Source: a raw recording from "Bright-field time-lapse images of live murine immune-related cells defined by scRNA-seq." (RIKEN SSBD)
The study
The depositors filmed single live mouse cells, then isolated each with an automated cell picker and assigned its type by single-cell RNA sequencing. One set covers three cell lines (T cell, leukemia, hematopoietic progenitor), apparently imaged as a mixture (inferred from the file name); the other covers primary blood CD4+ T, CD8+ T and B cells.

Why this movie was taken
It is one recording of many in a collection pairing live-cell images with sequencing-defined types, and was not chosen for any event. This cell was typed as the hematopoietic progenitor line. Greyscale bright field, Nikon Ti2-E inverted microscope, 20x objective, one focal plane, no fluorescent marker; brightness is optical contrast and depends on focus. There are 30 frames, 1 min apart, 0 to 29 min, with none dropped or averaged. The field is 32 x 32 µm, enlarged 4x to 400 x 400 px (0.08 µm per pixel), with one fixed contrast. The crop appears to be re-centred on the cell in each frame (inferred), so travel across the dish cannot be read. No treatment or stimulus is recorded; medium, temperature and substrate are unknown.

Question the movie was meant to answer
No specific question is recorded for this movie. What do the cell's shape, outline and internal texture look like over 29 min, and do they change?

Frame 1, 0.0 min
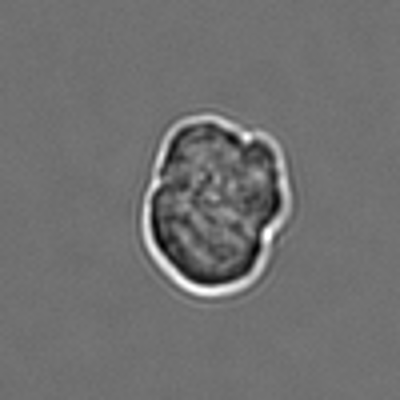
This is a single mouse hematopoietic progenitor-line cell, typed after filming by sequencing its RNA. Such cells usually grow in suspension, with a large nucleus in a thin shell of cytoplasm. Beneath the plasma membrane lies an actin cortex that myosin II keeps under tension. Where cortical tension is even, the cell rounds up; where the cortex contracts, weakens or polymerizes actin locally, the surface pinches, bulges or extends. With no stimulus recorded, the movie samples how this cortex and the cell interior behave on their own over half an hour.

At the start the cell is not a relaxed sphere. It measures roughly 12 by 15 µm and has a broad, smooth, rounded end and a lobed opposite half, where two sharp clefts set off a side bulge and a shallower notch indents the other flank. These lobes suggest uneven cortical tension, probably in a cell that is deforming or polarizing, though one frame cannot show movement. The outline is continuous, and the interior is filled with fine granules and streaks, probably organelles and nuclear relief overlapping in one focal plane; no nuclear boundary can be traced with confidence. The intact edge and textured interior argue against lysis, and there is no cluster of detached fragments to suggest advanced apoptosis.

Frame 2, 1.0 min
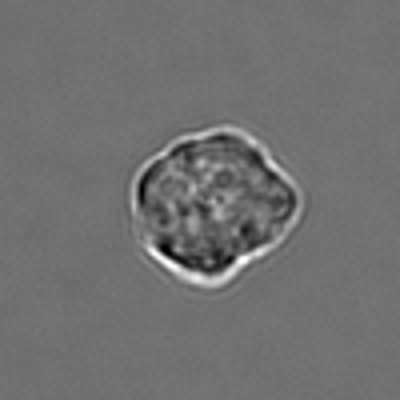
The cell remodels its surface within a single minute, which supports the earlier guess that it is actively deforming. The elongated, cleft outline has become a somewhat more compact one, about 14 by 12 µm, with several blunt corners separated by shallow indentations. Its long axis now lies more than 45 degrees away from the earlier one. The two sharp clefts are no longer recognizable, and their side bulge no longer stands out as a separate lobe. Probably myosin II relaxed where the cortex had been pinched while other patches tightened or yielded, shifting cytoplasm between lobes; a turn of the cell would also swing the axis. The outlined area falls by less than a tenth, which fits redistribution better than marked swelling or shrinkage. The several corners give little support to one stable polarity axis.

The streaked interior now shows small rounded and ring-like features, possibly vesicles or other organelles. Flow could have rearranged them, but rolling of the cell or a focus shift could also bring a different layer into view, so individual lobes cannot be matched securely. The edge remains continuous.

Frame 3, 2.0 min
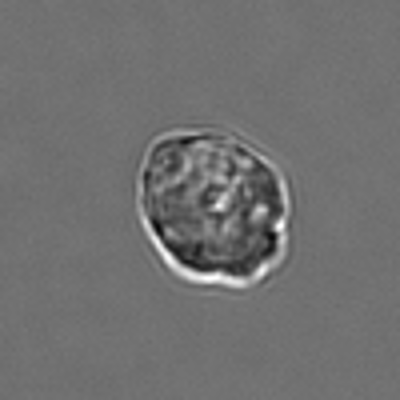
The cell smooths most of its surface while its irregularity gathers at one end, so cortical tension is probably evening out over the rest. The broad corners seen a minute ago have given way to a long, gently curved contour. Small, blunt lobes now sit at one end of a slightly oval body, set off by a narrow notch on one flank and a shallower dent nearby. A locally contracted cortex beside weaker, bulging patches would produce this, but small actin-driven folds would look similar. The lopsidedness could be a passing polarity; one frame does not establish a front or rear.

The projected area is essentially unchanged, so the cell is rearranging its outline without visible swelling or shrinkage, although one focal plane cannot report volume. Inside, compact bright bodies near the centre and a curved, ring-like feature toward the smoother end replace the earlier pattern, consistent with moving organelles or a different layer in focus.

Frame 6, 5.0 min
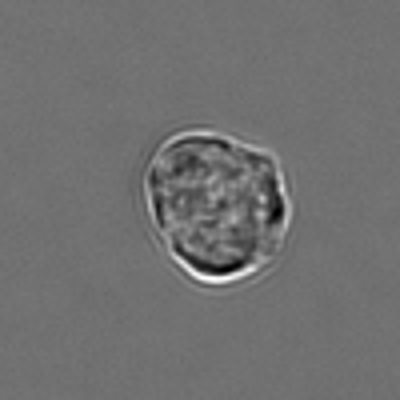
The cell keeps redistributing its surface irregularities, so the lopsidedness at 2 minutes looks like a passing state, not a settled front and rear. The lobed end first changes its pattern of notches, then by 4 minutes fills out as the cell lengthens to about 13 by 11 µm. A minute later the cell is compact again, near 12 µm across, with a blunt shoulder and shallow dent on one flank. Local cortical contraction and release, each lasting a minute or two, would explain this, though rolling could also bring new contours into view.

Along that flank, a narrow, smoother margin now lies outside the granular interior. It may be a low bulge where organelle-poor cytoplasm has pushed into weakened cortex, as in blebbing, or a thin actin-rich fold; its faint edge could also lie partly out of focus. The outlined area shows no sustained change and the edge stays intact, which suggests shape change without marked swelling or rupture.

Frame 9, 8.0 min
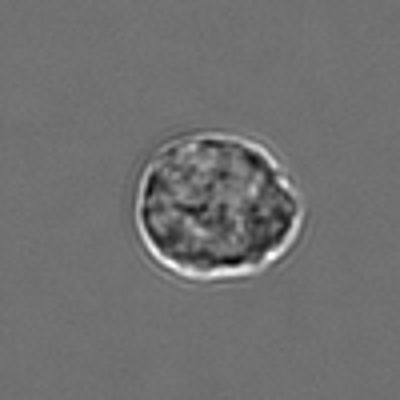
The cell keeps its cortex in motion but does not build any one protrusion. The smooth, organelle-poor margin seen at 5 minutes is gone a minute later, when the same flank carries shallow notches and the cell is about 13 µm long. A bleb refilled with cortex and pulled back by myosin, or a fold that collapsed, would fit this timing, though rolling could also have hidden the margin.

By 7 minutes the cell relaxes into a smoother oval, probably because tension evens out. Within the next minute it widens to about 13 by 12 µm and forms a blunt, tapered end bordered by a small indentation. Its long axis now lies roughly across the earlier one, so the cell has either reshaped or turned. Granular content reaches into the tapered end, which makes a clear, freshly formed bleb less likely there. The alternation between smooth and lobed outlines fits fluctuating cortical tension, with no lasting polarity or sign of rupture.

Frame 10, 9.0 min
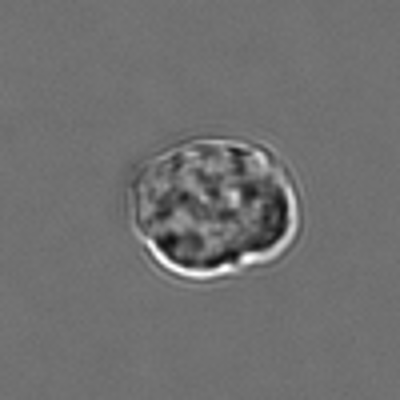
The cell pulls in or loses its tapered end within a minute and dents its cortex elsewhere, so contraction still shifts from patch to patch. The taper is now a broad, rounded lobe. A new notch on the adjoining flank separates it from a second rounded bulge, as expected if myosin II tightens a short stretch of cortex while the surface on either side yields. Rolling could instead have brought an existing furrow into profile. The shallow notch alone gives no reason to call this a cleavage furrow.

The end opposite the former taper has become blunt and faint-edged, starting abruptly where the strong rim stops. This may be a thinner, spreading part of the cell or a bulge tilted out of focus. Granular texture extends into it, so it is not a clear bleb. A dim, rounded body about 2 µm across now shows near the bulge, possibly a vacuole or other organelle. Overall length stays near 13 µm, and the cell remains intact.

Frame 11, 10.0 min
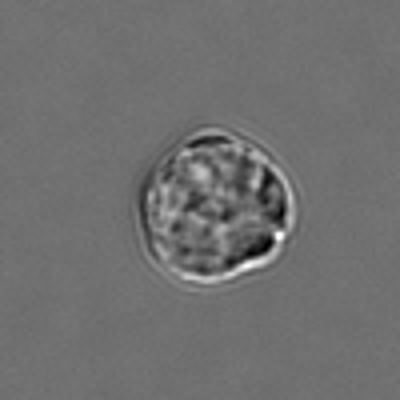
The cell rounds up overall, to about 12 by 12.5 µm, while its cortex yields at one spot and pinches at another. A smooth, shallow cap about 4 µm wide and 1 µm deep now bulges from a flank that was gently curved a minute ago. Granules stop at its inner edge, so cytoplasm may have pushed the membrane out in a small bleb where cortex weakened or detached. This evidence is weak, because a dark band of similar width also lines unbulged stretches of the cell edge as ordinary edge contrast. A thin actin-rich fold, or a corner of the cell seen edge-on, remains possible.

The notch seen at 9 minutes has opened into a gentle hollow, and a tight crease with a bright point marks the cortex a few micrometres away, with a small lobe between them. Contraction may have shifted along the cortex, or the cell may have turned. The blunt, faint-edged end has drawn in, so it was not a lasting extension. The dim rounded body can no longer be identified; it may have moved out of focus. The outline stays intact, with little change in projected area.

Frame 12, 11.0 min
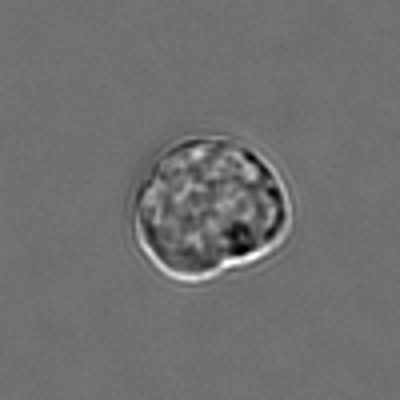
The cell flattens its smooth cap within a minute and evens out that side. Only a thin, shallow margin remains there, and granular content now lies close beneath the surface. If the cap was a small bleb, regrown cortex beneath its membrane and myosin II could have pulled it in; in other cells, blebs retract over 1 to 2 minutes (PMC4632591), so the timing fits. A collapsing fold or slight rolling would look similar.

The tight crease with its bright point has also opened, and the small lobe beside it has merged into a broad, rounded shoulder. Meanwhile, the gentle hollow on the adjoining flank has sharpened into a shallow notch, so contraction probably relaxed at one site while tightening nearby. A compact dark patch now lies just inside the notch, perhaps organelles or a fold seen in a different layer. The cell measures about 12 by 11.5 µm, with its edge intact and no lasting protrusion.

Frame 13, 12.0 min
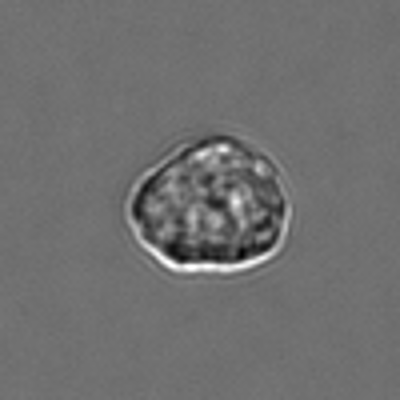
The cell releases its notch within a minute and flattens that whole flank, so contraction that had been focused at one point has probably relaxed or spread along the cortex. The rounded lobe beside the notch has drawn in, leaving a nearly straight stretch about 5 µm long with only a faint dent. The opposite side now rises to a blunt apex between straighter flanks, and the cell widens to about 13 by 11 µm. Cytoplasm pushed out of the flattened side could have filled these corners, although rolling could give a similar outline. Granular content reaches close to the apex, so it does not look like a fresh, organelle-free bleb.

The compact dark patch by the old notch has given way to a dark band along the flattened flank. This weakens the idea of a discrete organelle cluster: the band may be a sloping or folded surface, with focus affecting its contrast. The edge stays intact, and the notch, gone so soon, was not a progressing cleavage furrow.

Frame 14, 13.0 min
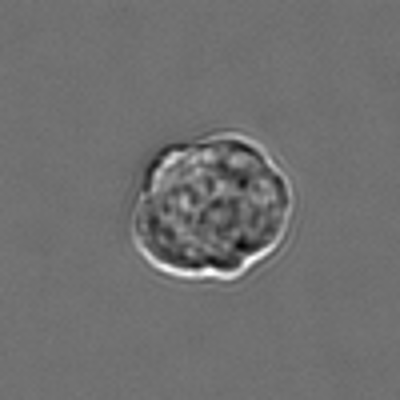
The cell breaks its smooth, flattened outline into several low lobes within a minute, so the even tension suggested at 12 minutes did not last. On the formerly flat flank, a blunt bulge about 3 µm wide now sits between a small notch and a shallow hollow. Cortex probably tightened at those two sites and yielded between them. The bulge is dark and lacks clear granules, so it could be a small bleb, but it has no sharp inner boundary like the cap at 10 minutes, and a fold remains possible.

Opposite, the apex has given way to two broad shoulders separated by a dip, and the cell is more compact, about 12.5 by 12 µm. Cytoplasm may have spread sideways from the apex, although rolling could also explain such widespread change. The dark band has shrunk to patches beside the new indentations, which favours surface relief over an organelle layer. The edge remains intact, with no lasting polarity.

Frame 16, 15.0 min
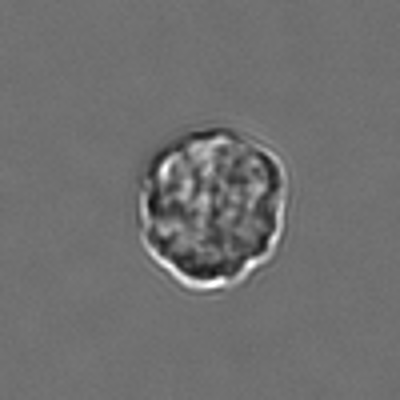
The cell dissolves its two-shoulder outline and keeps moving contraction around its cortex, swapping its long axis again from about 12.5 by 12 µm to 11.5 by 13 µm. By 14 minutes the small dark bulge is no longer distinct. That flank instead comes to a blunt corner between straighter stretches, while a sharp break with a faint, tiny bulge beside it interrupts the neighbouring side. By 15 minutes the break is gone and the corner has broadened into a rounded lobe about 5 µm wide, set between shallow hollows. Cortex probably tightened on both sides and pushed cytoplasm between them, although rolling could produce the same turn of the axis.

The lobe has a dark margin but granular texture close behind it, so it is not a clear bleb. The fine granules have become coarser light and dark patches, which more likely reflects a different focal layer or surface folds than organelles clumping. Projected area is little changed and the cell appears intact.

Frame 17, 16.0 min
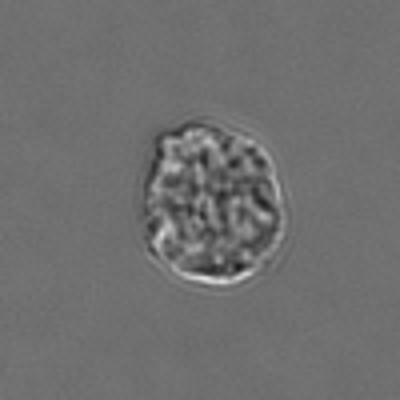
The cell smooths its lobed end and roughens the opposite one, so cortical tension has probably evened out at one pole while the cortex pinches at the other. The rounded lobe and its flanking hollows have merged into a broad, even curve, as expected if myosin II relaxed at the hollows and cytoplasm refilled them. At the far end, a small blunt corner about 2 µm wide now stands beside a shallow notch. Granular texture reaches into it, so a small fold or local pinch fits better than a clear bleb. The cell keeps its long axis, at about 11 by 13 µm, although rolling about that axis could also swap the contours.

The coarse interior patches have broken up into fine granules and short streaks again. This quick reversal supports the earlier reading of a focus or surface-relief effect over organelle clumping. A short, paired dark and bright streak near one flank could be a surface crease or an elongated organelle. The cell appears intact.

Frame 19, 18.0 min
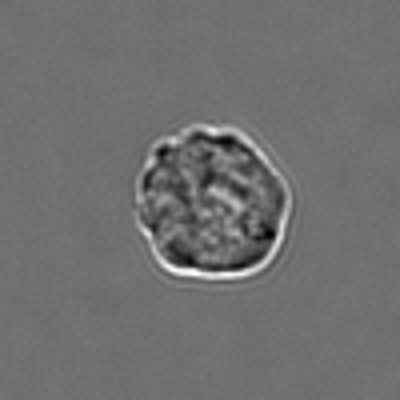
The cell gathers its contraction at one site, then spreads it along the flank, rounding from about 11 by 13 µm to roughly 12 by 12 µm. At 17 minutes the small blunt corner is no longer distinct, and a sharp notch undercuts a broader, beak-like lobe while most of the remaining outline is smooth. By 18 minutes the notch has opened to a shallow dent, and several low scallops 2 to 3 µm wide replace the lobe. Myosin II probably relaxed at the pinch while weaker contractions spread to neighbouring cortex, although rolling could bring other folds into profile. The notch's quick release again argues against a cleavage furrow.

The opposite side now forms a blunt corner between straighter stretches, without a clear bleb. Near the centre, a streak about 3 µm long lies beside dark bands, possibly a nuclear fold or a surface crease. The rim has brightened all round, so a focus change may also have revealed this layer. The cell remains intact.

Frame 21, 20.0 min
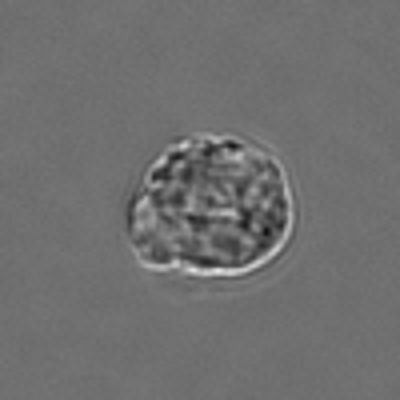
The cell briefly evens out its cortical tension, then lets one patch bulge. By 19 minutes the scallops have smoothed into a nearly round outline, about 12 by 12.5 µm, with a blunt tip at one pole and a small break in the rim on one flank. A minute later a lobe about 5 µm wide stands close to that break, between a sharp notch and a shallower indentation, and the cell has lengthened to about 13 by 11 µm. Cortex probably tightened at both edges and yielded between them, perhaps where the break marked a weak spot, although rolling could bring a lobe into profile.

The lobe is paler than the body but carries some texture and has no sharp inner boundary, so it is not a clear bleb. Along the flank beside it, however, a very faint, granule-free arc now stands 1.5 to 2.4 µm off the cell edge, where there was none at 19 minutes. It diverges from the edge, unlike an optical halo, so it is probably a thin membrane sheet or a shallow clear bulge lying mostly out of focus.

The central streak vanished at 19 minutes, and a similar one now lies at a different angle, which favours a crease or focal-layer change over a stable nuclear fold. The rim is thinner and uneven, partly from focus, with no sign of rupture.

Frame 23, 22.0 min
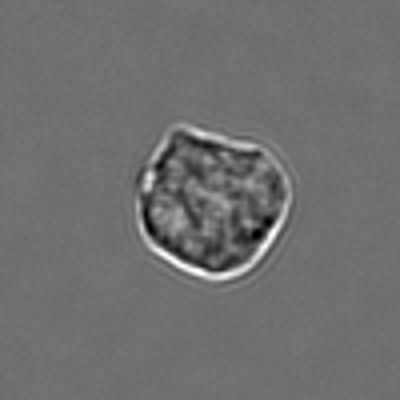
The cell roughens much of its surface, then draws it taut within a minute. By 21 minutes the 5 µm lobe and the faint arc beside it are no longer distinct; two unequal lobes, split by a narrow cleft, cap one end of a cell about 11.5 by 13 µm. A minute later that end is a nearly straight, slightly hollow edge about 7 µm long, running from a pointed corner to a blunter shoulder. Myosin II probably tightened a wide stretch of cortex, pulling in the lobes and leaving cytoplasm in the corners, although rolling could present another side. Granules lie close behind the corner, so it is not a clear bleb.

The rim, faint and ragged at 21 minutes, is now strong and continuous around a cell about 12.5 µm across, so its weakness was largely a focus effect, not membrane damage. Compact dark spots lie near the same flank in all three frames, possibly one organelle cluster or fold; if so, the cell rolled little.

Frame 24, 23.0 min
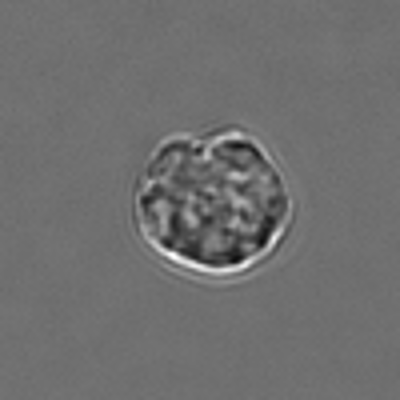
The cell folds its taut edge inward at one point, so tension that had been spread along about 7 µm of cortex is probably now concentrated in a narrow pinch. Two rounded lobes, about 3 and 5 µm wide, replace the straight edge and its pointed corner. Between them the rim of the larger lobe curls roughly 2 µm into the cell. Myosin II may have tightened at the cleft while cytoplasm filled the relaxing cortex on both sides, although buckling of slack surface would look similar. The cleft is one-sided, which gives little support for division.

A small bright break on the neighbouring flank and the dark material on the opposite flank stay near their earlier positions. This makes large rolling less likely, so most of the change is probably true deformation. A very faint arc also begins to separate from the flank carrying the dark material, to about 1.6 µm, perhaps a thin clear margin like the one at 20 minutes. The same end was cleft at 21 minutes, hinting at a site that pinches repeatedly. The cell is slightly shorter, about 12.3 by 11.5 µm, and appears intact.

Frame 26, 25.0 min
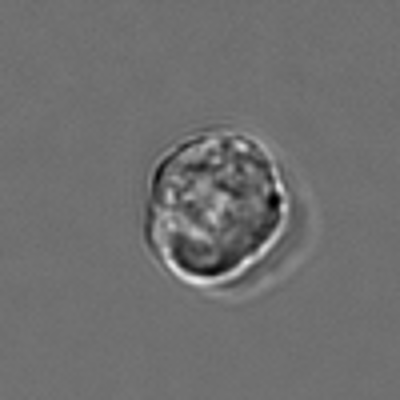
The cell releases its cleft and spreads a thin, clear film beyond its granular body, wider and farther out than the faint arcs at 20 and 23 minutes. By 24 minutes the two lobes have merged into a rounded outline about 12.4 by 11.6 µm, so the pinch probably relaxed and cytoplasm evened out. A faint film with a blunt corner now stands 2 to 3 µm off one flank. A minute later it is gone there, and a similar film arcs along the neighbouring side.

The film diverges from the cell edge, so a simple optical halo explains it poorly. It lacks granules, as expected of a lamellipodium or ruffle pushed out by actin polymerization, though a bleb out of focus is possible. The cell may have withdrawn one sheet and grown another, or turned and carried it round.

At 25 minutes a shallow bulge lines the flank opposite the film, and a dark spot about 1 µm wide, perhaps an organelle or fold, lies at the rim. The main body remains intact.

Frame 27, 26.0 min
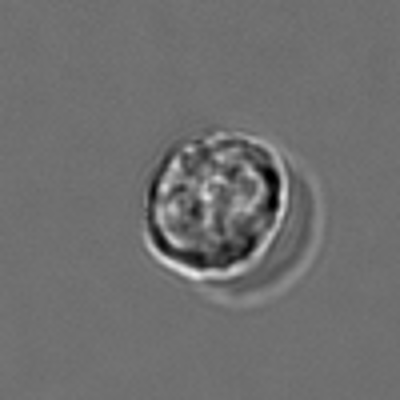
The cell holds its clear protrusion in place and gives it a smoother, rounder front. What was a faint film a minute ago is now a distinct crescent reaching about 3 µm beyond the same flank, with both ends tapering into the body. This weakens the lamellipodium reading at 25 minutes: an even, granule-free arc fits membrane bulging out under fluid pressure at least as well as a sheet pushed by actin. Its very low contrast suggests it is thin or filled with dilute fluid, so a broad blister is possible, though part of the sharper edge could come from focus.

The granular body stays a slightly oval 13 by 11 µm, so the crescent adds to the cell's outline without a visible loss from the body: crescent included, the cell now covers about a fifth more area than at 22 or 23 minutes. The shallow bulge opposite the crescent is no longer distinct, so cortex there probably tightened. The dark spot at the rim has become a patch 3 to 4 µm long near the crescent's base, which favours a fold or surface relief over one compact organelle. The strong body edge shows no rupture, but a blister that grew and persisted could mean membrane stress.

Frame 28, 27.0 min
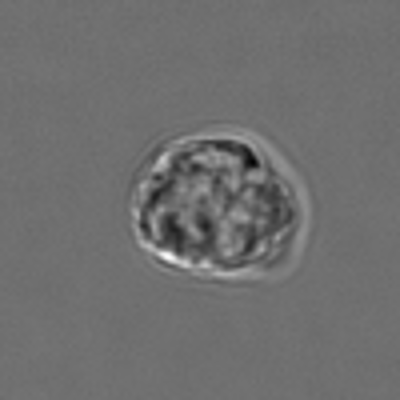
The cell appears to fill most of its clear crescent with granular cytoplasm within a minute. The body widens toward that side from about 11 to 13 µm, while the granule-free margin narrows from about 3 µm to about 1 µm, widening only at one corner. The whole cell, margin included, stays about 14 µm long, so the body probably moved into the protrusion instead of the membrane simply being pulled back. Its total outlined area still falls by about a tenth, so some membrane may have drawn in too. Cortex may have loosened at the crescent's base, letting organelles flow in behind a bleb-like bulge; tilting of the cell, bringing the body over the margin, could look similar.

The strong edge that divided body from crescent has broken into thin streaks, which fits a yielding cortex, though the weaker rim all round also suggests a focus change. The margin's outer edge, an even arc a minute ago, now has a straighter flank and a blunt corner. One shrinkage does not settle whether the protrusion reflects membrane stress, but there is no sign of rupture.

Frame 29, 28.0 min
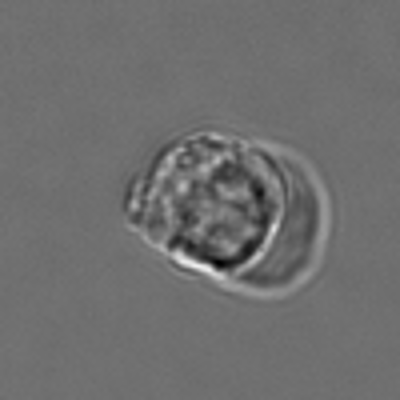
The cell drives a large, clear bulge out of the same flank, now about 4 µm deep. Fluid cytoplasm has probably entered a bleb where membrane came away from the cortex. The bulge's smooth arc, lack of granules and sharp curved inner boundary, perhaps the old cortex holding organelles back, favour this over an actin-driven lamellipodium. Its faint internal shading suggests dilute cytoplasm. Bulge included, the cell now covers over a quarter more area than at 22 or 23 minutes.

A knobbly, granular lobe about 3 µm wide stands at the opposite pole, and the whole cell lengthens from about 14 to 16 µm. The rounded main body is about 11 µm across, but with the lobe the granular part still spans about 12.5 µm, close to the 13 µm of a minute ago. Contraction may have squeezed material to both ends, or the body may have tilted over the protrusion at 27 minutes and swung back since.

A clear protrusion mainly on one side since 25 minutes hints at polarity, as in bleb-led migration, with the lobe perhaps a contracted rear, but re-centring hides any travel. Membrane stress is also possible. The outer edge remains continuous, with no sign of rupture.

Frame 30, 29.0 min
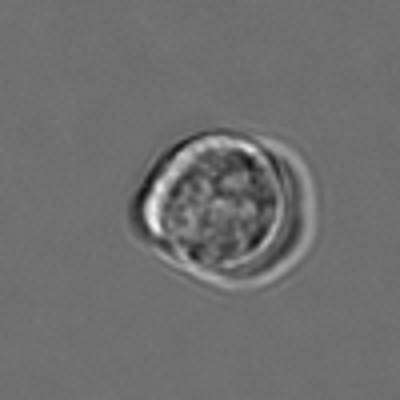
The cell partly draws in its clear bulge and spreads what remains around the body. Its depth falls from about 4 to 2.7 µm, while a thin granule-free margin now continues along the neighbouring flank, where body and outer edge met a minute ago. Regrown cortex may be pulling the membrane back as fluid shifts sideways, although a tilt of the cell could redistribute the margin too. The granular body stays near 11 µm across and becomes rounder, so this time the bulge shrinks without organelles filling it.

The knobbly lobe at the opposite pole has smoothed into a small taper, which weakens the idea of a contracted rear in the 28-minute note. The broad bright rim on that side partly reflects focus.

The movie therefore ends with a clear protrusion still present, after earlier lobes and notches that mostly lasted a minute or two. Bleb-led polarity and early membrane stress both remain possible; the continuous outer edge shows no rupture.

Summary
This hematopoietic progenitor-line cell reshapes its surface throughout the movie. Its contractile actin-myosin cortex probably drives this, pinching where it tightens and letting cytoplasm bulge where it yields, although no marker reports either protein.

Two clefts and a side bulge at 0 min are unrecognizable by 1 min. Until 24 min, notches, corners and lobes mostly last a minute or two: a shallow cap at 10 min is nearly gone at 11 min, a notch at 17 min opens by 18 min, and an inward cleft at 23 min releases by 24 min. None progresses toward division, and no front persists.

Clear, granule-free membrane first shows as a faint arc at 20 min, then vanishes. From 23–24 min it returns and stays in some form: a film up to 2.8 µm out at 24 min, a crescent about 3 µm deep at 26 min, a narrow margin at 27 min, a bulge of about 4 µm at 28 min and 2.7 µm at 29 min. It resembles a large bleb, perhaps pushed out by cytoplasmic pressure. The outer edge stays continuous, with no visible rupture.

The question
The movie answers the descriptive question partly. Shape and outline clearly change: the cell is lobed at 0 min, notched at 9 min, scalloped at 18 min, cleft at 23 min, and a rounded granular body with a clear margin at 29 min. The granular body usually spans 11–13 µm; the whole cell reaches about 16 µm at 28 min. Outlined area holds within about a tenth from 1 to 24 min, then rises by over a quarter with the bulge at 28 min.

Internal texture also varies, from streaks at 0 min to coarse patches at 15 min, finer granules at 16 min and coarser patterns again at 25–27 min. One focal plane cannot separate organelle movement from rolling or focus, and no nucleus can be traced. Cause, volume and migration remain unanswered, and one cell cannot define its type.

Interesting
1. The late protrusion excludes granules behind a sharp inner boundary (26, 28 and 29 min). It could be bleb-led polarity or early membrane stress. Another cell of this line in the collection raised a similar clear cap about 3 µm deep, lost it by 3 min and kept reshaping to 29 min, so such a cap can be reversible and need not mean damage. I am fairly confident of a clear compartment, but not of its cause. Membrane and F-actin labels, with annexin V and a viability dye, filmed for longer without re-centring, would help separate these.

2. As the bulge grows (27–28 min), the rounded main body narrows from about 13 to 11 µm while a granular lobe appears at the opposite pole. Contraction may squeeze material to both ends. Confidence is low, because body plus lobe still span about 12.5 µm and tilting could mimic this. Three-dimensional volume imaging, with and without myosin II inhibition, would test it.

3. The same end appears cleft at 21 and 23 min, taut between them. A cortical patch may contract repeatedly. Confidence is low, with only two episodes and possible rolling. Faster imaging of labelled myosin II alongside a surface landmark would show whether it returns to one site.

